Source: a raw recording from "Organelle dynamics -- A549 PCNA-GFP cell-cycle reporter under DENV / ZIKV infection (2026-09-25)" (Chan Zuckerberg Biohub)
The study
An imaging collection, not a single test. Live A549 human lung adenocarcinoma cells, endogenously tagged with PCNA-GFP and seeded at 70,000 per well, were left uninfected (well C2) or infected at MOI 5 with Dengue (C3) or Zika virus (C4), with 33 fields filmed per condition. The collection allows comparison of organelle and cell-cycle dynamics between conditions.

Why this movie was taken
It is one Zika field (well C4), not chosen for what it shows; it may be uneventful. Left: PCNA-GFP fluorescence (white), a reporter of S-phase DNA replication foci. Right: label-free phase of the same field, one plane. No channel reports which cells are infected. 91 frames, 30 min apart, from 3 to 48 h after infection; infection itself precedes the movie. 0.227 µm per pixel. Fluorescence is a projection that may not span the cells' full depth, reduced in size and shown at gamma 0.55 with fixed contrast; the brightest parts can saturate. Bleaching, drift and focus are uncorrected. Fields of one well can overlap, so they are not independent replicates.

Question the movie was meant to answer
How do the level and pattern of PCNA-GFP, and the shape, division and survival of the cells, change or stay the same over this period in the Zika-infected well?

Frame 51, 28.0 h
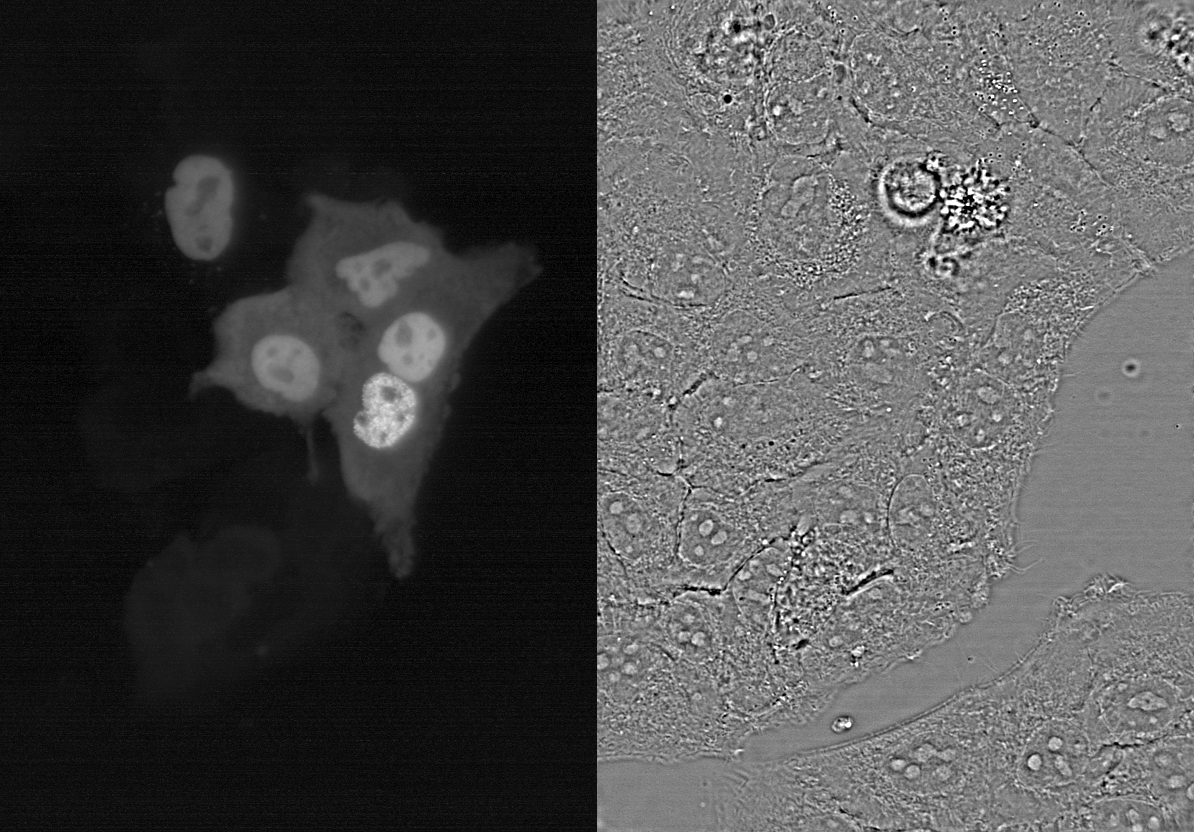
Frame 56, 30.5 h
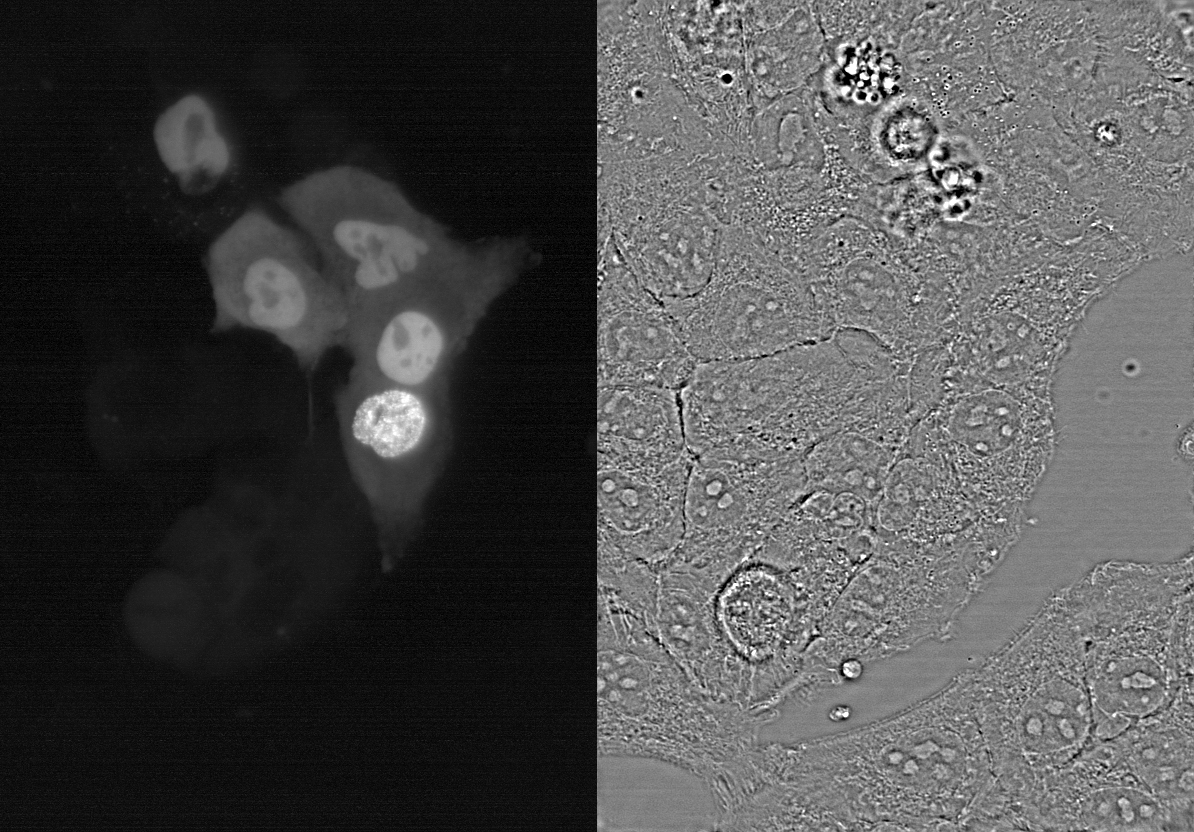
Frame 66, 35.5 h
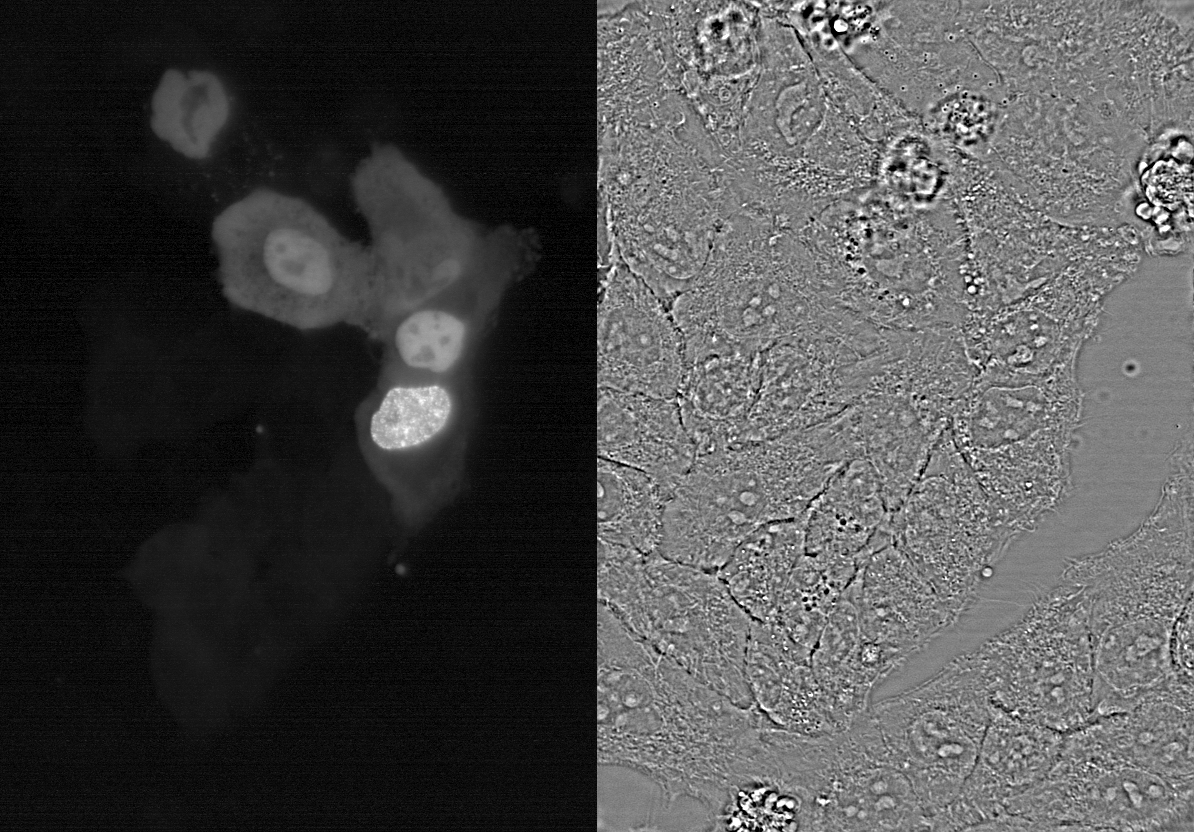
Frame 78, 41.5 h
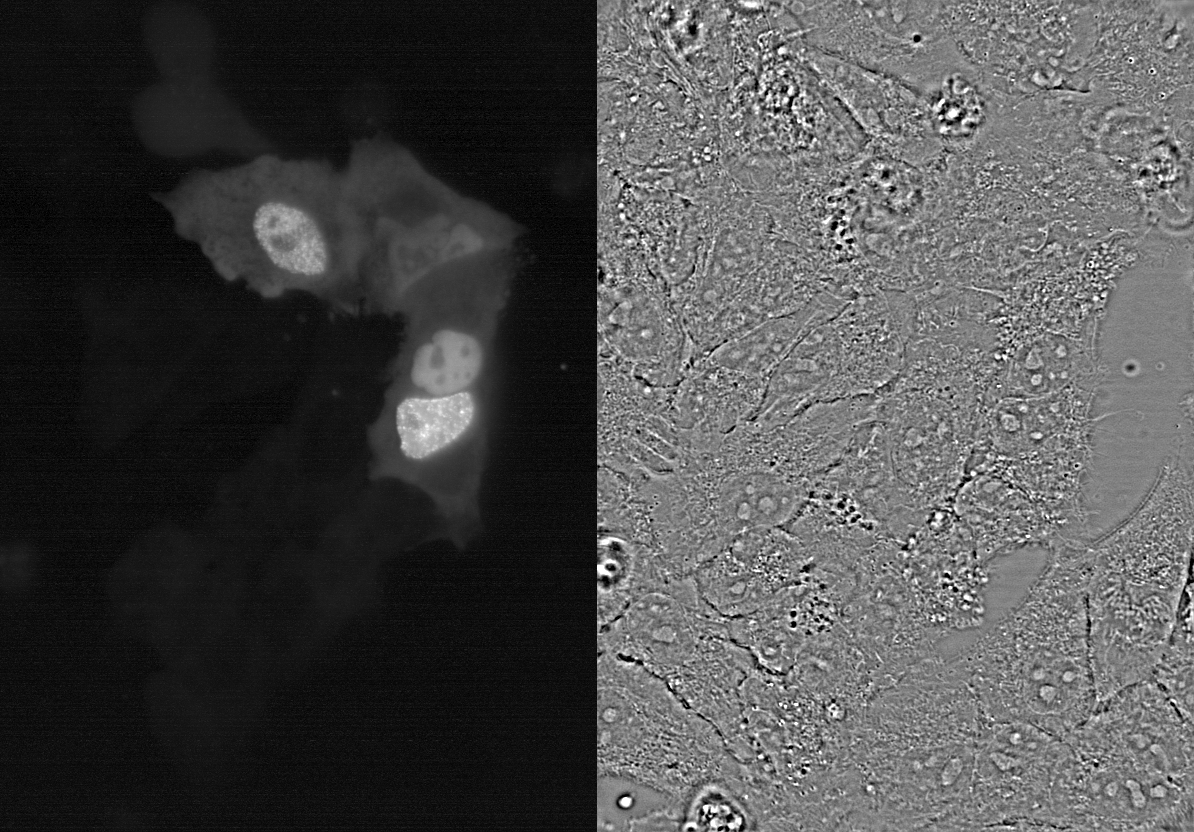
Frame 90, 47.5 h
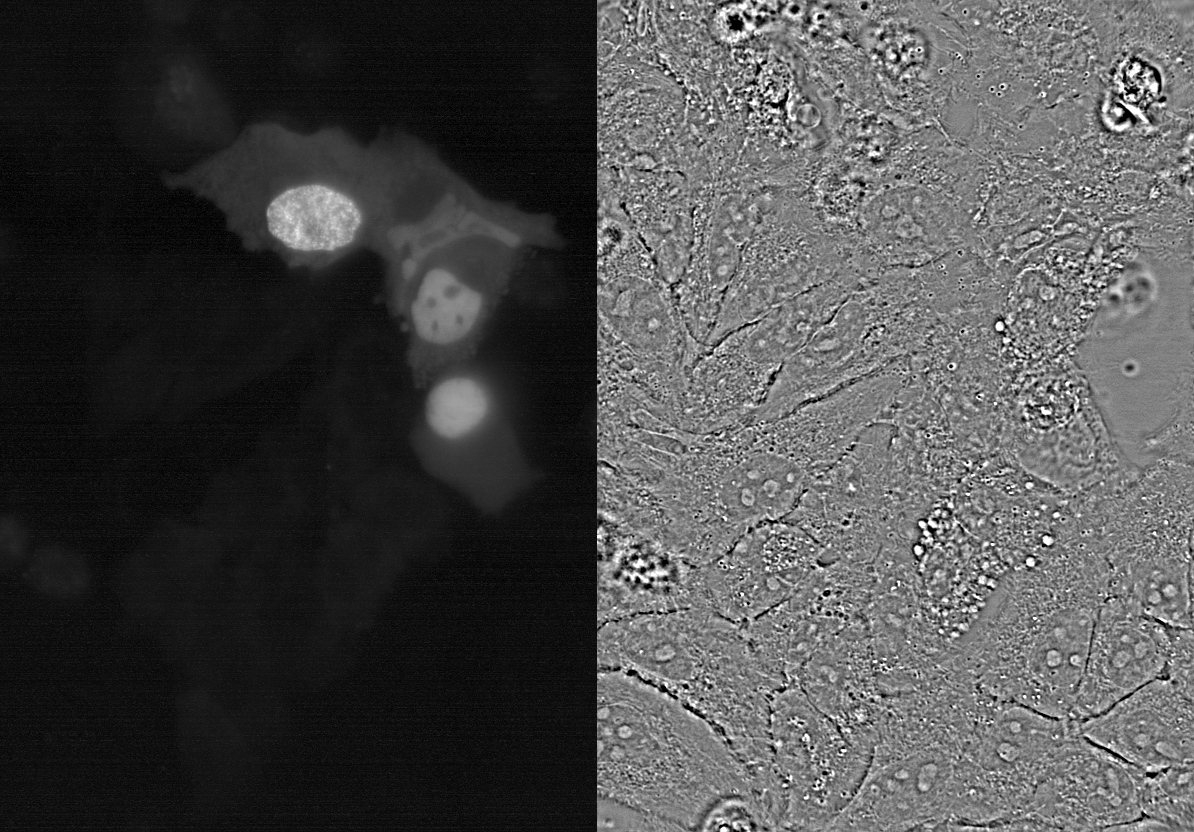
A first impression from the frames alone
A 19-20 h S phase ends by gradual fading of fine foci, without the coarse late pattern its parent generation showed. Seen: foci appear at about 25.5 h, stay fine to granular with a bright rim in later frames, and lose contrast from 42.5 to 45 h. The two parent cells both passed through few, large, bright foci (10.5 h and 14 h) just before their foci vanished. Known: large foci mark late-replicating heterochromatin. Inference: late domains may not have been replicated normally. Replication stress, limited nucleotides or unloading of stalled clamps could explain it, and the cell collapsed about two hours after the foci faded. The left-pair daughter in S from 39 h also still has only fine foci at 48 h, although nine hours may be too early to judge.

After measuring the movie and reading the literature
Zika-well cell never shows late DNA-copying pattern
In a Zika-infected well, one cell spent about 19 hours copying its DNA without ever forming the large bright copying spots seen near the end of all 17 uninfected copying periods we could judge, lost its small spots slowly, and died about 2 hours later; whether the virus caused this is untested.

What could not be tested comes first: whether this cell was infected, whether its DNA was fully copied, and whether spots lay outside the projection. Cause and mechanism are therefore inference.

PCNA forms spots where DNA is being copied. Near the end of S phase in these cells the spots become fewer, larger and brighter, then vanish within one or two frames. Both parents in this field did so. So did 17 of 17 uninfected S phases whose late stage could be judged, 8 measured and 9 by eye, and 9 of 10 in the Zika movies.

The tenth is this daughter. Spots appeared at 25.5 h and its first 6 h of S phase resembled controls. By 10 h it lagged: fine contrast 0.059 against 0.082-0.115 in six uninfected daughters. It kept fine grain, a bright rim and nucleolar dots, never coarsened, and faded from about 41.5 to 45 h. Phase looked intact to 46.5 h; collapse came at 47 h. An uninfected S phase of at least 16 h still coarsened, so length alone is not the reason.

Several measurements cut the other way. Contrast dipped near 34 h and recovered. Blurring a parent by 3 px reproduces the daughter's numbers, so defocus is excluded on visibly sharp foci rather than by measurement. The projection may not span the nucleus; a depth artefact is unlikely because all other judged cells show coarse spots in the same projection. One case in 10 against none in 17 is not a statistical difference. A Zika-well cell entering S at 38 h was progressing at the low edge of normal, and another that died in S about 11 h in cannot be judged. The first reader's second example is too early to count: an uninfected cell of similar S age also has only fine spots. I therefore withdraw any general rule about late entry.

The likeliest reading is that replication faltered before the late programme in a stressed cell, and PCNA came off as forks stopped. Low-dose hydroxyurea in HeLa cells gives a similar picture, but those cells divided. Zika progenitors are reported to carry DNA damage without Chk1 activation, so a checkpoint block should not be assumed. General decline before death remains possible, though it explains the fading better than the coarse stage missing hours earlier.

The observation is firm for one cell. What remains new is an example, without a drug, of a missing late PCNA pattern followed by death; scoring all archived fields would show whether it is commoner in infected wells.

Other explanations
(1) General pre-death decline, not replication control: about 22%. For: death 2 h after foci were lost. Against: clear separation from controls by 10-12 h of S (35.5-37.5 h), some 9-11 h before collapse, with phase normal to f88.
(2) Sporadic, non-viral replication stress or damage inherited at division: about 13%. For: sister never entered S; 9 of 10 judged Zika-well S phases were normal. Against: 0 of 17 uninfected, but one well, three fields, related cells.
(3) S completed through many small foci, then G2: about 4%. For: rim and nucleolar dots. Against: slow end; untested without DNA content.
(4) Focus, depth or projection artefact: about 6%. For: reversible dip at f63; 3 px blur mimics the numbers; the projection may miss planes. Against: sharp foci and nucleolar edges by eye, parents and 17 controls coarse in the same projection, several hours without coarse foci.

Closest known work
Nearest: PMC3447815 (opened), HeLa live PCNA chromobody; 200 uM hydroxyurea gives S of 16-20 h vs about 8 h, small diffuse foci, no mid/late pattern. Same: long S, fine foci, missing late pattern. Differs: drug, HeLa, synchronised, cells completed S and mitosis. Left as new: the same kind of picture without a drug, in one Zika-well A549 cell, with slow fading and death.
PMC9093132 (passages): Zika in neural progenitors, gamma-H2AX without ATM/ATR/Chk1/Chk2 activation, mitotic catastrophe; no S-phase foci in the passages read.
PMC9606669 (passages): A549 with Zika, DNA-PKcs; no S-phase imaging in the passages read.
PMC5133962 (passages): p53 and genotoxic stress in Zika progenitors.
PMC6985105 (abstract only): DNA breakage in Zika-infected astrocytes.
Hammack et al. 2019 J Virol (not opened, reference): from memory, reports S-phase arrest after Zika, so the general link may already be published.

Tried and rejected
Defocus: 2 px is not enough, 3 px mimics the numbers; rejected on visible sharpness, not by a nucleus-level measurement. Unsampled coarse stage: every frame 76-91 viewed, earlier frames measured. Bleaching: mean stable. 'Long S phases fade': an uninfected one of at least 16 h coarsened. Generation effect: uninfected daughters coarsen, as does a Zika-well daughter entering S at 14 h. Left-pair daughter as second case: rejected as too early, although its fine contrast is low (0.056 at 8 h vs 0.070-0.096 in six uninfected daughters). C4_0221 daughter as second case: withdrawn, died too early. Time-of-entry split: withdrawn as a finding because the 38 h entrant in C4_0004 runs against it. Its micronucleated neighbour fades (0.033 at f91) but is abnormal and filmed for only 7.5 h. Failures: automatic tracking lost the daughter after f73 and some clustered control nuclei; coarse area also rises at S onset, so it is read only later.

